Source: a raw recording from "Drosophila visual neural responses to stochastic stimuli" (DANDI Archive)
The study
The authors image neurons of the motion-detection circuit in the optic lobe of living fruit flies by two-photon microscopy during visual stimulation. They alter ion channel expression in single cell types to ask how input timing affects the speed tuning of motion detection. Mi1 is a medulla neuron that excites the direction-selective T4 cells.

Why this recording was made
It is one of many in the collection, from a female control fly with no manipulation listed (Mi1_GC6f), for comparison with flies whose Mi1 channels were altered. Nobody chose the clip for its content, so it may be uneventful. Single greyscale panel: GCaMP6f in Mi1, brighter when calcium rises; excitation 930 nm. 195 frames cover 0 to 59.69 s, about 0.31 s apart, each the average of 4 raw frames (5057-5836 of 10105) at a stated 13 Hz (the series header says 3 Hz, taken as an error), so faster changes are blurred. Smoothed by 1 px, fixed contrast, enlarged 2x. Frames appear already motion-corrected, so jumps or black margins may remain; bleaching is uncorrected. Stripes or uniform flicker are probably stray stimulus light. Scale, orientation and stimulus timing are unknown; no structures are labelled.

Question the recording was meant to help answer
How does calcium in Mi1 neurons vary over time during visual stimulation in an unmanipulated fly?

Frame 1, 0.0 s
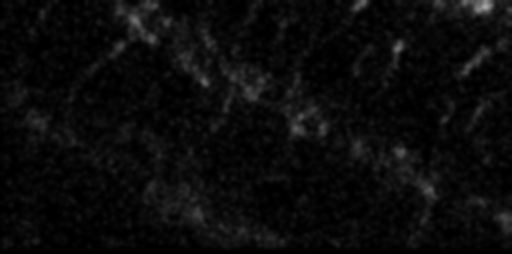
Mi1 neurons repeat column by column across the fly's medulla, so the population carries a map of the visual field. Other work shows that each Mi1 has dendrites in layers M1 and M5 and outputs in M9/10 [PMC6845231], and excites T4 there with acetylcholine [PMC5435463]. L1, which carries lamina signals from photoreceptors, is a main input, and activating L1 lowers Mi1 calcium [PMC6079023]. Brightening reduces L1's glutamate release and Mi1 calcium rises, but this sign inversion needs both glutamate- and GABA-gated chloride channels and survives loss of the glutamate channel from Mi1 alone [PMC6845231], so relief of L1 inhibition is only part of it. The study asks how Mi1's own channels set the timing of the signal T4 receives, hence the interest in an unmanipulated control.

Here a row of clumped arbors crosses the field obliquely, with thin processes leaving it on both sides, so it is probably the middle arbor layer, M5. A fainter, more diffuse band lies roughly alongside and is probably another arbor layer of the same cells; which one cannot be assigned without the orientation. GCaMP6f is dim in most arbors, consistent with low calcium, and stronger in a few terminals and neurite segments. One frame cannot tell whether those hold more calcium, express more indicator or simply lie better in focus. Nor can it show whether the cells are at rest or responding; only changes over time can.

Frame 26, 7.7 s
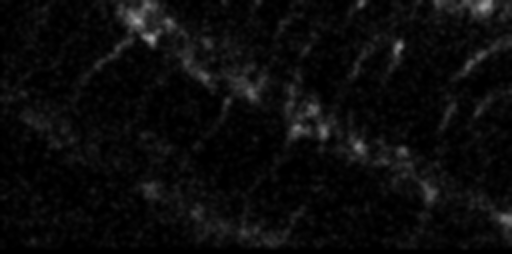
Mi1 calcium rises and falls column by column, so these cells are active, not resting. The central arbor climbs by 3.7 s, peaks near 5.2 s together with its neighbour, and has fallen by 6.5 s, while the arbor at the upper end of the row follows another schedule, strong at 2.5 s, weaker at 3.7 s and strongest at 6.2 s. That staggering argues against stray light or a shared focus shift as the sole cause, although nearly every structure brightens a little together at 6.2 s. The small bright terminal above the row also varies. The staggering fits local contrast reaching each column at its own time: brightening there would relieve L1 inhibition, and calcium would fall as the drive fades, though stimulus timing is unknown.

The fainter band fluctuates in step: its part nearest the upper arbor's neurite is stronger at 2.5 and 6.5 s, and the stretch beneath the central columns at 5.2 s. This supports its being a second arbor layer of the same Mi1 cells, with depolarisation probably spreading along the connecting neurite to open calcium channels at both depths.

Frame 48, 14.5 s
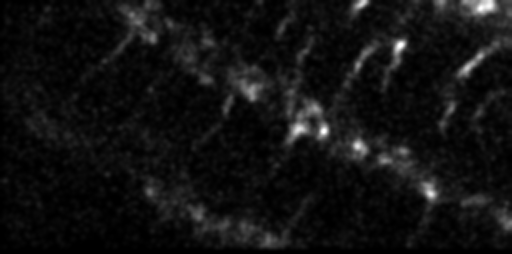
Mi1 calcium keeps fluctuating column by column, now including a stronger transient in a single column. The central arbor rises by 9.8 s, dips at 10.5 to 10.8 s and peaks at 12.3 s, with its neurite brightening on both sides of the arbor, while the columns below it stay dim. The upper arbor instead peaks at 10.5 to 10.8 s, during the central dip. The central transient fits depolarisation spreading through one cell and opening calcium channels along its length, including one spot in the diffuse band that brightens with it at 12.3 s. By 13.2 s the central signal has largely fallen; GCaMP6f's own decay may outlast the fall in calcium, so the drive was probably brief.

By 14.5 s activity is broader: several columns toward the lower end of the row and the neurites on their far side brighten together, as does the diffuse band, while the upper arbor is weaker than at 9.8 to 10.8 s. A brighter patch of stimulus spanning those columns could explain this, though a slight focus shift may contribute.

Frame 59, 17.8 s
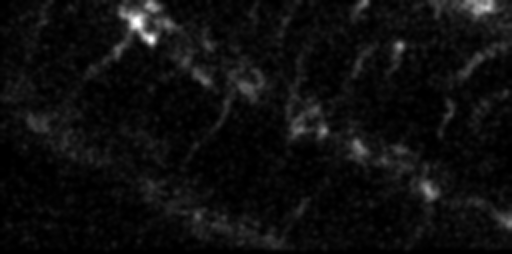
Mi1 activity passes from the lower columns to the central column and then to the upper end of the row, so different parts of the visual map are driven in turn. The lowest columns, the small terminal above the row and the curved neurites beyond it peak at about 15.1 s. The central arbor and the column just below it are also strong then, dip at 15.4 to 15.7 s, and are strongest at 16.0 s. The central arbor loses most of its signal by 16.9 s, whereas the columns below it stay active past 17 s before declining, so the fading is itself staggered; it probably mixes ending drive, calcium clearance and GCaMP6f decay. The dip is brief, so movement may contribute, although the upper arbor does not share it.

The upper arbor stays weak until about 17.2 s, then rises sharply by 17.8 s along with its neurite. Opposite changes within one row are hard to explain by stray light or bleaching, and fit local brightening relieving L1 inhibition there. The diffuse band follows: its stretch beneath the central columns dims while its far end, toward which the upper neurite runs, brightens. That strengthens the reading of one Mi1 population with arbors at two depths.

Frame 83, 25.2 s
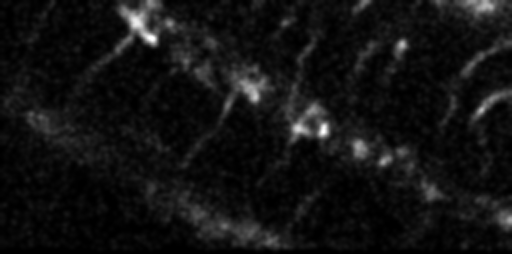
The upper Mi1 cell reaches its largest calcium signal, then ebbs, and later many columns recover at once, so drive to neighbouring parts of the visual map can coincide as well as alternate. The upper arbor and its neurite peak near 18.8 s, stay strong to 19.4 s, fade by 20.3 s and are weakest near 22.5 s. As it ebbs, the faint column just below it brightens between 20.6 and 22.2 s, while the lower columns stay dim. The central arbor is recovering by 21.5 s, so these cells keep partly separate schedules. A brief rise shared by central, upper and lower columns at 23.1 to 23.4 s soon fades.

By 25.2 s the upper and central arbors are strong, together with the column beside the central one, its neurite, some lower columns and a separate curved neurite that was faint before. A stimulus brightening a wide area could relieve L1 inhibition in all these columns; a small focus shift may add to it. Uniform stray light is unlikely, because the lowest bright column is weaker than at 17.8 s and the dark background is unchanged.

The diffuse band again follows: the part reached by the upper neurite is brightest around 19 s, dims and returns with the upper arbor, as expected if each Mi1 carries depolarisation to both depths.

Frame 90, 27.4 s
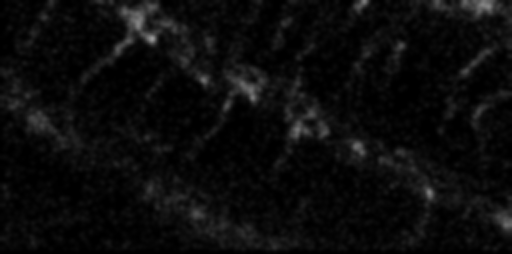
The broad coactivation breaks up within about a second, as central and lower Mi1 cells peak and then lose calcium while the upper cell dips and recovers. The central arbor, its neurite on both sides and several lower columns are strongest at 25.5 s, still elevated at 25.8 to 26.2 s and much weaker by 26.5 s. That last fall is quick enough for GCaMP6f's own decay to account for part of it, so the drive probably ended abruptly, perhaps as local darkening restored L1 inhibition and closed calcium channels.

The upper arbor dims by 25.8 s and is stronger again at 26.5 to 26.8 s. The diffuse band's far end brightens too, while the stretch beneath the central columns fades, again linking the two arbor depths. The far end is brighter at 26.8 s than the modest upper arbor would predict, so it probably also holds the arbor of a further column outside the field. These opposite changes make a shared focus shift an unlikely sole cause.

The small terminal above the row stays bright until 26.2 to 26.5 s, outlasting the central arbor. The lowest columns also hold their signal to 26.2 s, so it probably belongs to one of those cells rather than clearing calcium more slowly.

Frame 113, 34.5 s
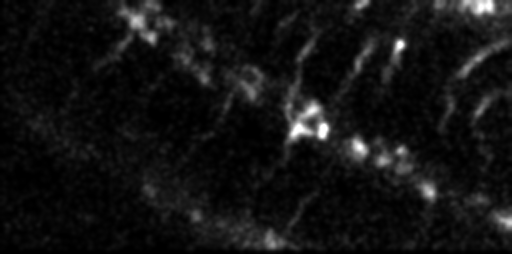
Mi1 cells in the central and lower columns go from a quiet spell to a strong shared calcium rise, while their upper neighbours respond much less. Calcium changes modestly until 33.2 s: the upper arbor reaches similar small peaks at 28.3 and 29.8 s, the column beside the central one and the lower columns rise briefly near 28.9 s, the central arbor has small rises at 28.3 and 30.8 s, and all are weaker at 32.0 s. By 34.5 s the central arbor, the lower columns and the neurites on the far side of the row from the diffuse band are far brighter, yet the column between the central and upper arbors changes little. This fits brightening restricted to part of the visual map, relieving L1 inhibition there.

A neurite nearer the lower columns now appears, running to the brightest spot in the diffuse band, which rises together with the central and lower arbors. Depolarisation therefore seems to reach the second depth in these columns. The band's far end stays faint although the upper arbor is fairly bright; that end probably includes arbors of a column outside the field, so it is a poor guide to the upper cell.

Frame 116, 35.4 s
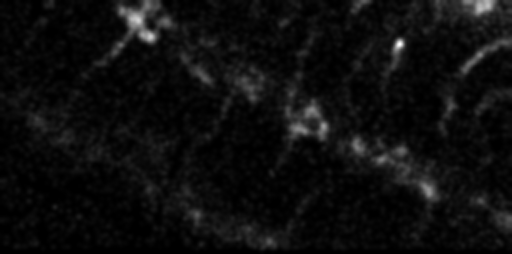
The Mi1 cells in the central and nearest lower columns lose most of their shared calcium rise in under a second, while the upper cell keeps its signal. The central arbor and the nearest lower columns are still strong at 34.8 s, weaker by 35.1 s and dim by 35.4 s, and nearby neurites fade with them; the lowest column and the small terminal above the row fade less. Drive to the central columns probably ended around 34.8 s, perhaps as local darkening let L1 inhibit them again; GCaMP6f's decay likely smooths the true fall. Nearly everything, the upper arbor included, dips at 35.1 s, so a small movement or focus shift may add to the first step.

The upper arbor and its neurite recover by 35.4 s to about their brightness before, so a general loss of light or bleaching cannot explain the decline. Near the lower columns, one curved neurite persists while its neighbour fades, which suggests that different cells follow separate schedules even side by side.

In the diffuse band, the bright spot reached by the neurite near the lower columns falls by more than half, in step with the central and nearest lower arbors above, as expected if each cell's calcium changes at both depths.

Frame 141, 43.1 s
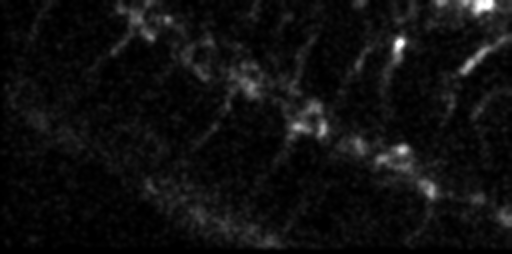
Calcium first rises in the lower Mi1 cells, then the central cell produces a strong transient largely on its own, and activity finally returns to the lower columns. At 36.9 to 37.2 s the lower columns, the small terminal and the curved neurites beyond the row are bright. Every structure then dims at 37.5 s, so movement or a focus shift probably contributes to that drop. The central arbor is dim at 37.8 s, very bright at 39.1 to 39.4 s with its neurite, and weak again by 40.6 s, while the lower arbors change little. This fits brief brightening confined to about one column, relieving L1 inhibition there. The adjacent neurite brightens too, though the next arbor barely changes.

The upper arbor is weaker at 37.8 to 39.4 s, recovers at 40.6 to 40.9 s and fades again, keeping its own schedule. In the diffuse band, one spot beneath the central columns brightens and fades with the central arbor, supporting coupled depths.

The small terminal above the row dims during the central peak but is bright from 41.8 s, as a lower arbor strengthens. It therefore probably belongs to a different cell, most likely that lower column's Mi1, since its process points that way.

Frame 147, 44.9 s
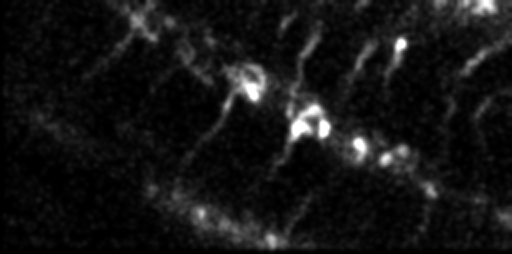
The Mi1 calcium rise moves up the row column by column, so drive reaches neighbouring points of the visual map in sequence. The lowest columns strengthen from 43.4 s and are strong at 44.0 s. The central arbor climbs steeply between 43.7 and 44.3 s with its neurite, while the next arbor up stays dim until a modest rise at 44.6 s, then jumps by 44.9 s with its own neurite. By then the lowest columns have faded, which argues against a shared light or focus change, although a slight dip in several cells at 44.6 s may be movement. A bright feature drifting across these columns could relieve L1 inhibition in turn, but independent local flicker could produce the same order by chance.

The diffuse band's stretch beneath the central columns also brightens by 44.9 s, again supporting coupled depths. The small terminal above the row weakens along with the lower columns, consistent with its belonging to one of them.

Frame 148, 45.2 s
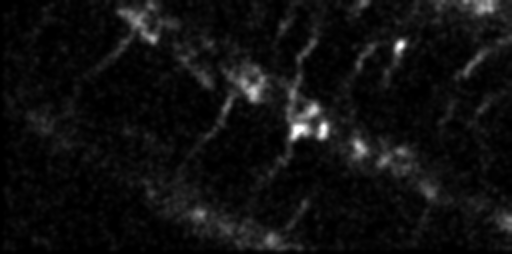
The Mi1 cells of the central and neighbouring columns begin losing calcium just after their peak, while the upper cell hardly changes. The central arbor is still the strongest but dimmer, especially in its upper branch, and the next arbor up drops from saturated to moderate within one averaged frame; because both were clipped at their peak, the real falls are larger than they look. A fall this quick, close to GCaMP6f's own decay, suggests that drive ended almost at once, perhaps as L1 inhibition returned. However, the small terminal and most lower arbors fall at the same step, and several outlines change slightly, so a small movement or focus shift may account for part of the loss.

The upper arbor gains only a few per cent and its neurite does not brighten, so the climb up the row seen at 44.9 s does not visibly continue to it, and the faint column between them does not rise either. The diffuse band dims beneath the central columns, in step with the two arbors above, while its far end stays unchanged like the upper arbor.

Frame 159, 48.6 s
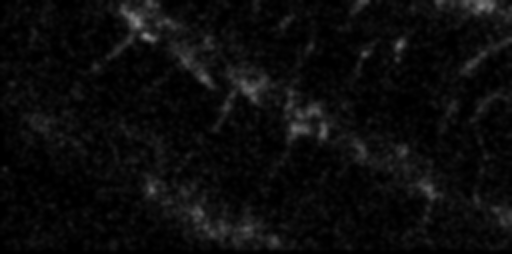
The central Mi1 cell goes through a second calcium rise before activity ebbs along nearly the whole row. Its arbor is already dim by 45.8 s, partly recovers at 46.5 s, peaks again with its neurite at 47.4 s, and falls by 48.6 s. This fits renewed brightening in its column, then returning L1 inhibition. Most of the row shares this rise: the upper arbor and the faint column below it peak at 47.1 s, one frame before the central arbor, and lower columns are strong at 47.1 to 47.4 s. The cells differ more in how they fade, the upper arbor by 47.7 s and the lower columns and small terminal only after 48.0 s.

By 48.6 s the central and lower arbors, the small terminal and the bright distant patch are all weaker together. Widespread darkening could do this, but several outlines also change, so a focus shift may contribute.

The diffuse band's bright spot beneath the central columns dims by 46.8 s, returns with the central arbor at 47.4 s and fades with it, supporting coupled depths. The rest of the band remains visible at 48.6 s, including a spot nearer the upper end that does not follow any one arbor in the row and may belong to a column outside the imaged plane.

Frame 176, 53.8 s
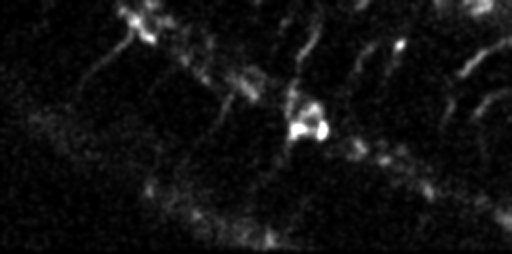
Mi1 cells pass through a lull of about 2.5 s, then regain calcium in stages and end in a strong rise centred on one column. Through 51.1 s most arbors stay dim but keep recognisable outlines, so the ebb at 48.6 s was probably a real loss of drive rather than mainly a focus shift; the exception is a brief rise near 50.8 s in the column next to the central one. The upper arbor recovers first, by 52.0 s, peaks near 52.6 s and has fallen back by 53.5 s, while that neighbouring column fades. By 53.8 s the central arbor and its outer neurite are far brighter, the upper arbor is strong again, and the lower columns roughly double from a low level. Brightening strongest at the central column would relieve its L1 inhibition most.

The small terminal above the row and the distant curved neurites also brighten at 53.8 s, so the drive was not confined to that column; since every arbor brightens in the same frame, a small focus change may add to it. The diffuse band brightens most at one spot, the place that has brightened with the central arbor before. That is what coupled depths predict when a single cell responds most strongly, and the rest of the band, serving other columns, changes less.

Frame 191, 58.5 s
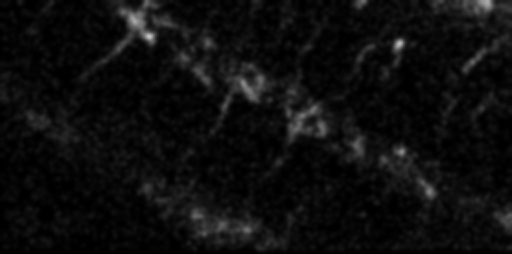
The central Mi1 cell reaches a further peak and then loses its calcium in two phases, while activity elsewhere in the row continues on other schedules. Its arbor and both neurite segments are strongest at 54.5 s, when the upper arbor also peaks, stay strong at 54.8 to 55.1 s, drop sharply by 55.4 s, then linger at a lower level before dimming further by 58.5 s. The fast phase suggests that drive to this column ended abruptly, perhaps as L1 inhibition returned; the residue could be slow calcium clearance or weak continuing drive. The upper arbor falls too, is weakest near 56.9 to 57.2 s, then recovers with its neurite by 58.5 s, while the lower columns stay active until about 57.8 s, so bleaching cannot explain the pattern.

The small terminal outlasts the central peak along with the lower columns, as expected if it belongs to one of them. In the diffuse band, the spot that brightens with the central arbor falls with it. The neighbouring stretch instead brightens around 56.9 to 57.8 s, when the column next to the central one is active, and the part reached by the upper neurite also keeps its own timing. Calcium at the two depths thus changes together column by column, though the central arbor's altered outline at 58.5 s leaves room for a small focus shift.

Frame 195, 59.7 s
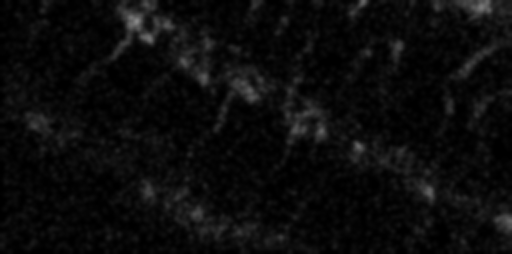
Mi1 calcium ebbs to a low level across most of the row, and no column starts a new strong transient before the recording ends. The largest drop comes at once, by 58.8 s: the upper, central and lower arbors, the small terminal and the diffuse band beneath the central columns all weaken together. Returning L1 inhibition over a wide area could do this. However, the distant curved neurites become visible over a longer stretch at that moment and arbor outlines change, so a small movement or focus shift probably contributes.

Afterwards the upper arbor partly recovers by 59.1 s, while the central and lower arbors stay dim, suggesting weak or no renewed drive there. The diffuse band's far end is clearer again at 59.7 s, but its central stretch stays faint.

Over the minute, calcium in these unmanipulated Mi1 cells rose and fell repeatedly, partly column by column, in transients of roughly half a second to three seconds. Without stimulus timing, their response delay cannot be measured.

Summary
Mi1 neurons repeat column by column across the medulla, mapping the visual field. Other work shows that brightening reduces glutamate release from L1, Mi1 calcium rises and T4 is excited; both glutamate- and GABA-gated inhibition shape this response [PMC6845231]. Here GCaMP6f reports repeated calcium rises in neighbouring Mi1 arbors, lasting roughly half a second to three seconds. The central arbor peaked near 5.2, 12.3 and 16.0 s, the last after the lowest columns peaked at 15.1 s. The upper arbor followed partly separate timing, rising at 17.8 s as the central one declined and peaking at 18.8 s. Many columns were active together at 25.2 s. At 34.5 s a shared rise in central and lower columns left the upper cell less affected, and by 35.4 s the central cell had dimmed while the upper cell stayed bright. The central cell was active largely alone at 39.4 s, and activity climbed from lower to central columns from 43.1 to 44.9 s. After a lull from 48.6 to 51.1 s, the central column rose strongly from 53.8 to 54.5 s; most columns were dim by 59.7 s. Relief and return of L1 inhibition is my inferred cause.

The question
Partly answered. Calcium in these unmanipulated Mi1 cells fluctuates repeatedly, partly in step between columns and partly independently. The frames at 25.2 s (broad activity), 35.4 s (upper arbor bright, central arbor much dimmer), 39.4 s (central arbor nearly alone) and 48.6 s (widespread ebb) show this best. The upper and central arbors are almost uncorrelated over the minute, whereas adjacent lower columns often rise together. Opposite changes within one row, and baselines that do not fall, rule out bleaching or uniform stray light as the sole cause. Shared drops in every structure, as at 37.5 and 58.8 s, probably include movement or focus shifts. Without stimulus timing, the movie cannot show which changes are visually evoked, or give response delay or contrast preference. Frame averaging and GCaMP6f kinetics blur fast events, and durations rely on the stated 13 Hz.

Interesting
1. The two arbor depths change together column by column. Each of the upper, neighbouring and central arbors has a matching place in the diffuse band, in the same order along it, whose calcium follows that arbor (correlations about 0.83, 0.77 and 0.95, far above the same traces shifted in time). The connecting neurites follow too. This fits depolarisation reaching both depths of one Mi1. The band's far end and one spot near its middle follow the row poorly and probably belong to columns outside the imaged plane. Confidence is moderate to high, since shared focus shifts inflate agreement somewhat. Label single Mi1 cells and image both depths with voltage and calcium indicators.

2. The small terminal above the row outlasts the central peaks at 26.2 and after 54.5 s because it belongs to another cell: over the minute it follows one lower arbor (correlation 0.91), toward which its process points. Slow local clearance is therefore not needed. Confidence is moderate to high. Trace it in a volume stack and map its receptive field.

3. Activity climbed from lower to central columns from 43.1 to 44.9 s, and lower columns also led the central and then the upper one at 15.1 to 18.8 s, perhaps following drifting features. Confidence is low: other shared rises, as at 34.5 s, show no such order and the columns have no consistent lag over the minute, so independent flicker could produce it. Align responses to the stimulus, and test whether the order repeats and reverses with direction.

